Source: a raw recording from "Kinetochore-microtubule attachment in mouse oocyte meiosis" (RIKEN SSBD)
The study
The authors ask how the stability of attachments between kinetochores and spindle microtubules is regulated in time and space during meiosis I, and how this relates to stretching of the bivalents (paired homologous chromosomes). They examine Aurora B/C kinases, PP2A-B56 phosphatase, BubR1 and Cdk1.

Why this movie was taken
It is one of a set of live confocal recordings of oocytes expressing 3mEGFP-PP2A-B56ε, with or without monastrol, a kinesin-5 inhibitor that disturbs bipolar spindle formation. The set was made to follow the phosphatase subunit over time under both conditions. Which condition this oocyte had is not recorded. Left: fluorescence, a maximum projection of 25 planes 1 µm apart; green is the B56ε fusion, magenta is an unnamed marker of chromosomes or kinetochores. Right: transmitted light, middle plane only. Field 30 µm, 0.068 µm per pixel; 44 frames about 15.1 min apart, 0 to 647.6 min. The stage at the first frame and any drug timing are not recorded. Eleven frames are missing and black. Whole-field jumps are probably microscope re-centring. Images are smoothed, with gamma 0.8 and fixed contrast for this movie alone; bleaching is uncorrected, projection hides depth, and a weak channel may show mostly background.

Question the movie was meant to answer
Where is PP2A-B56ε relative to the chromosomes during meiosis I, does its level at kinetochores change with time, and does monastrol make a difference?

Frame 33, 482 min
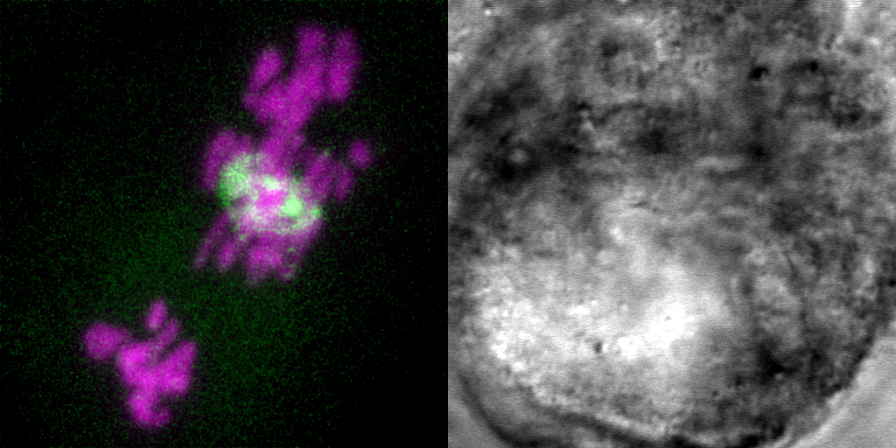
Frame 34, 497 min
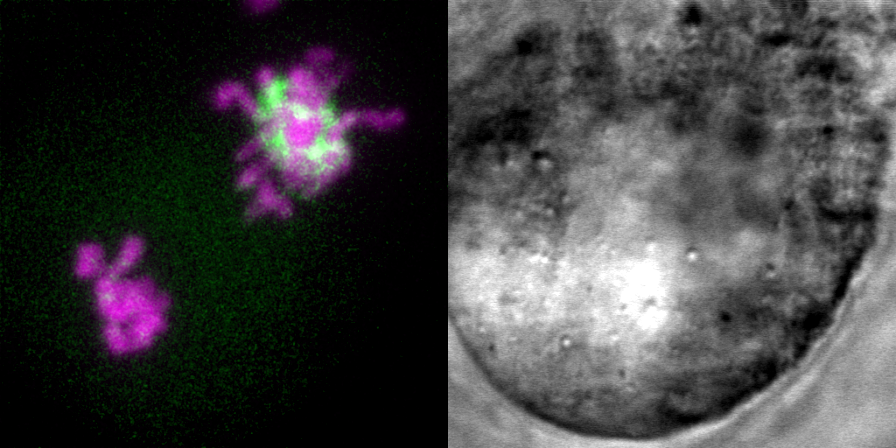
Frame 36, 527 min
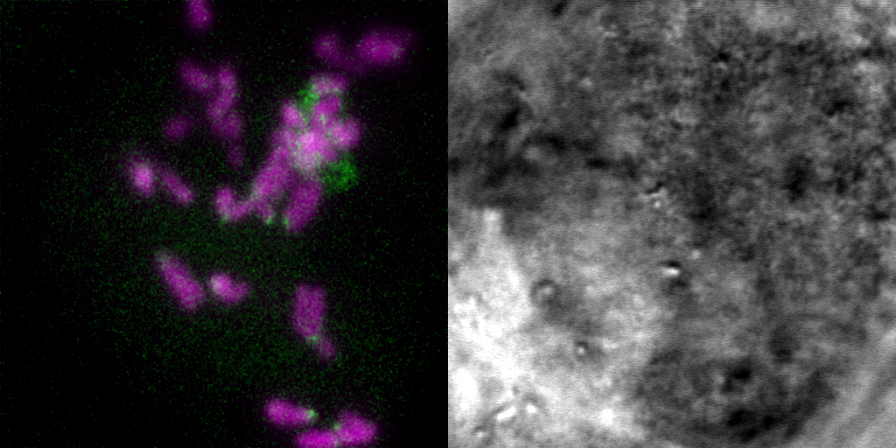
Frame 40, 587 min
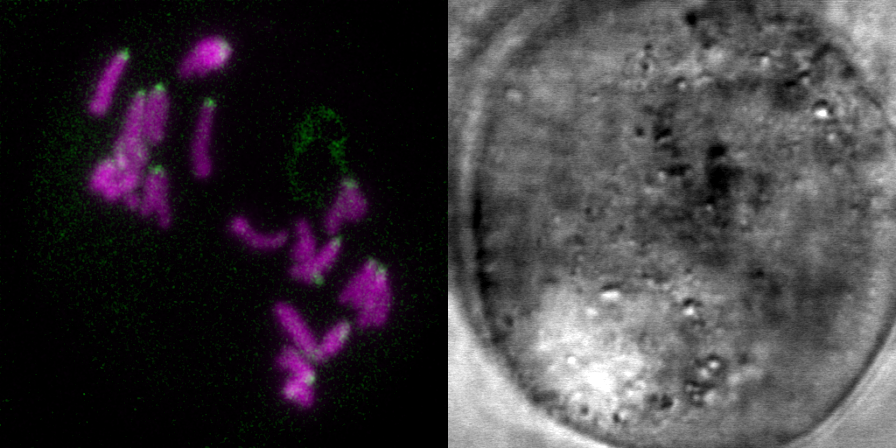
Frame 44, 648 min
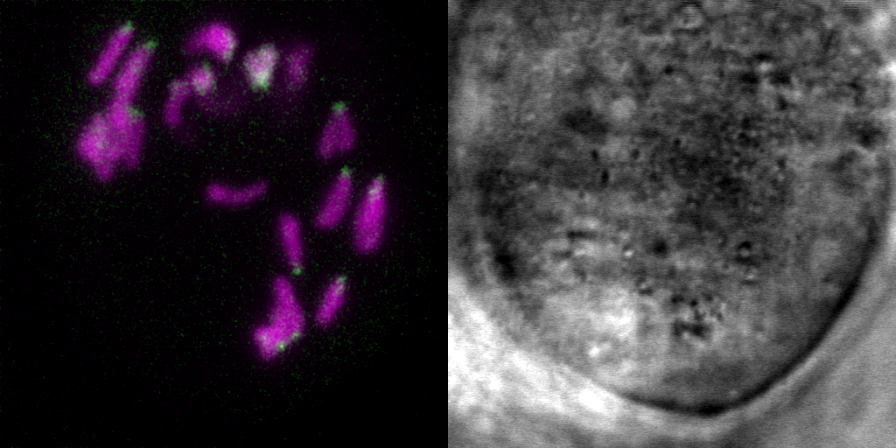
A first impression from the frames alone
A hollow PP2A-B56ε loop outlives the chromatin it surrounded, then thins to an arc and disappears. Seen: at 587 min B56ε outlines an oval loop of about 4 by 6 µm with no chromosome in it. The loop fades at 602 min, is a partial arc at 617 min and is gone by 648 min, while tip foci on nearby chromosomes persist. Inference: persistence without chromatin means the structure has its own scaffold. Because the loop lies inside the cell outline rather than at its edge, one possibility is a midbody or contractile ring at a neck seen face-on, with the oversized polar body stacked above or below the oocyte; its disappearance could then be closure or abscission. A relic membrane shell or a dismantling midzone are alternatives. Nothing in the background predicts B56ε on such a structure.

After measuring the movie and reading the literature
A fading phosphatase ring after chromosome separation
In one of two mouse oocytes that were filmed dividing, a phosphatase subunit gathered between the separating chromosomes, and about an hour after that body was last seen a faint chromosome-free loop, probably its remnant, faded from view over the next hour.

Some tests this claim needs cannot be run: the projection removes depth, there is no midbody, microtubule or membrane marker, and three frames are missing just before the loop. The only other movie that clearly divides, L5, shows no such structure, so this is 1 of 2 dividing oocytes.

What is seen in L8 is clear. About 15 min after separated chromosomes appear at 422 min, B56-epsilon forms a disc of about 8 um among them, which becomes a bright body with a dimmer centre between diverging sets. Its signal peaks at 497 min and is about 40% of that at 527 min (the peak is clipped). At 587 min a thin two-lobed loop, about 4 by 6 um, lies inside the rounded outline with no chromosome signal on it. An equally optimised search found nothing as strong at 25 other places in frames 40, 41 and 42; by frame 44 the loop is not distinguishable from background, 2 of 25 null fits reaching it. Kinetochore foci do not dim, so bleaching is not the cause. The observation is confirmed.

The projection could have produced part of it. A tilted disc or shell can look like a loop, and a structure leaving the 25 um stack would look like fading. Chromosome bodies enter view at the end, so axial movement is real; the chromosome beside the loop stays equally bright, but may lie at another depth.

The interpretation is partly supported. That the structure has a non-chromosomal scaffold is reasonable. Closure or abscission is not supported: no shrinking is measured from 587 to 617 min, though incomplete rims limit this, and no neck is visible in the one transmitted plane. I favour a remnant of the central spindle or early midbody (about 65%). The statement that nothing predicts B56 there is wrong: B' subunits are on the HeLa midbody and B'-epsilon binds phosphorylated RACGAP1 (PMC5586252), the KIF4A-PP2A-B56 complex works at the anaphase central spindle, KIF4A is at the mouse oocyte midbody, and a RACGAP1/MKLP1 cap there is transient. Against my reading, MKLP1 itself persists after division, and L5 lacks the body; L5's late haze makes its intensity test imperfect.

Cause of loss, monastrol status and overexpression are untested. What is left as new is one live oocyte example of a known B56 location.

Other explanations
1. Closing contractile ring or midbody, then abscission (first reader's lead idea): about 10%, counted inside the 65% above. For: right place and stage. Against: no sign of shrinking between 587 and 617 min (fits 3.5 x 4.6, 3.9 x 8.9, 5.2 x 7.6 um). But the first fit took one lobe and later rims are incomplete, so growth is not established and constriction during the black frames (37-39) is untested.
2. Fading because the loop leaves the 25 um imaged depth: about 35%, as a cause of the fading whatever the loop is. For: chromosome bodies newly appear in frames 42 and 44, so objects or focus move in z. Against: the chromosome beside the loop in projection stays at 63, 62, 63, 65, which says little if it lies at another depth; the earlier body was already dimming after 497 min.
3. Relic membrane shell or ER-like sheet: about 10%. For: thin rim, empty inside, two lobes. Against: the earlier body starts as a filled disc between separating chromosomes. No membrane marker.
4. Overexpressed-fusion aggregate: about 15%. For: three-EGFP fusion, absent in L5. Against: appears at anaphase, at the equator, and hollows. Overexpression could also enlarge a genuine midzone pool.
5. Unknown or unrelated structure appearing during the black frames: about 10%.
6. Noise, bleaching and bleed-through: excluded for frames 40-42.

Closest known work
Nearest opened paper: PMC5586252. Same: PP2A-B' family on the midzone/midbody; PP2A catalytic, scaffold and B'-gamma1 imaged on the HeLa midbody, and B'-epsilon binding Plk1-phosphorylated Cyk4 in vitro. Differs: somatic cells, epsilon not imaged in the passages read, no late fading loop.
PMC7108865 (opened) and PMC12357305 (opened): state that KIF4A and PP2A-B56 act at the anaphase central spindle, citing Bastos 2014, which I did not open. Somatic mitosis.
PMC6065292 (opened): KIF4A at the mouse oocyte midbody at anaphase-telophase I; no phosphatase.
PMC10654508 (opened): MKLP1/RACGAP1 ring and cap in mouse oocyte midbodies, cap regressing by late telophase I; MKLP1 persists in a remnant; no B56 in the passages read.
PMC6398977 (opened) and PMC7072534 (opened): B56 at centromere and kinetochore; passages searched show no oocyte midbody pool.
Left as new: one live mouse oocyte in which tagged B56-epsilon forms a midzone-like body and, later, a fading hollow loop.

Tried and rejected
First null test (loop optimised, null not) was unfair and is replaced by the equally optimised one, which removes the apparent trace in frame 44. Reading the loop as enlarging was dropped, because the frame-40 fit takes mainly the lower lobe and rims are incomplete afterwards. Ellipse fits give unstable sizes, so integrated signal uses hand-placed envelopes. Registration of frames 40-44 was used only to note drift of about 20-30 px. L5 was viewed at green gain 2 through anaphase and measured like L8; no disc or loop, but late haze at 0.78-0.92 prevents calling the intensity test cleanly negative. Neck search in transmitted light found none, one plane only.

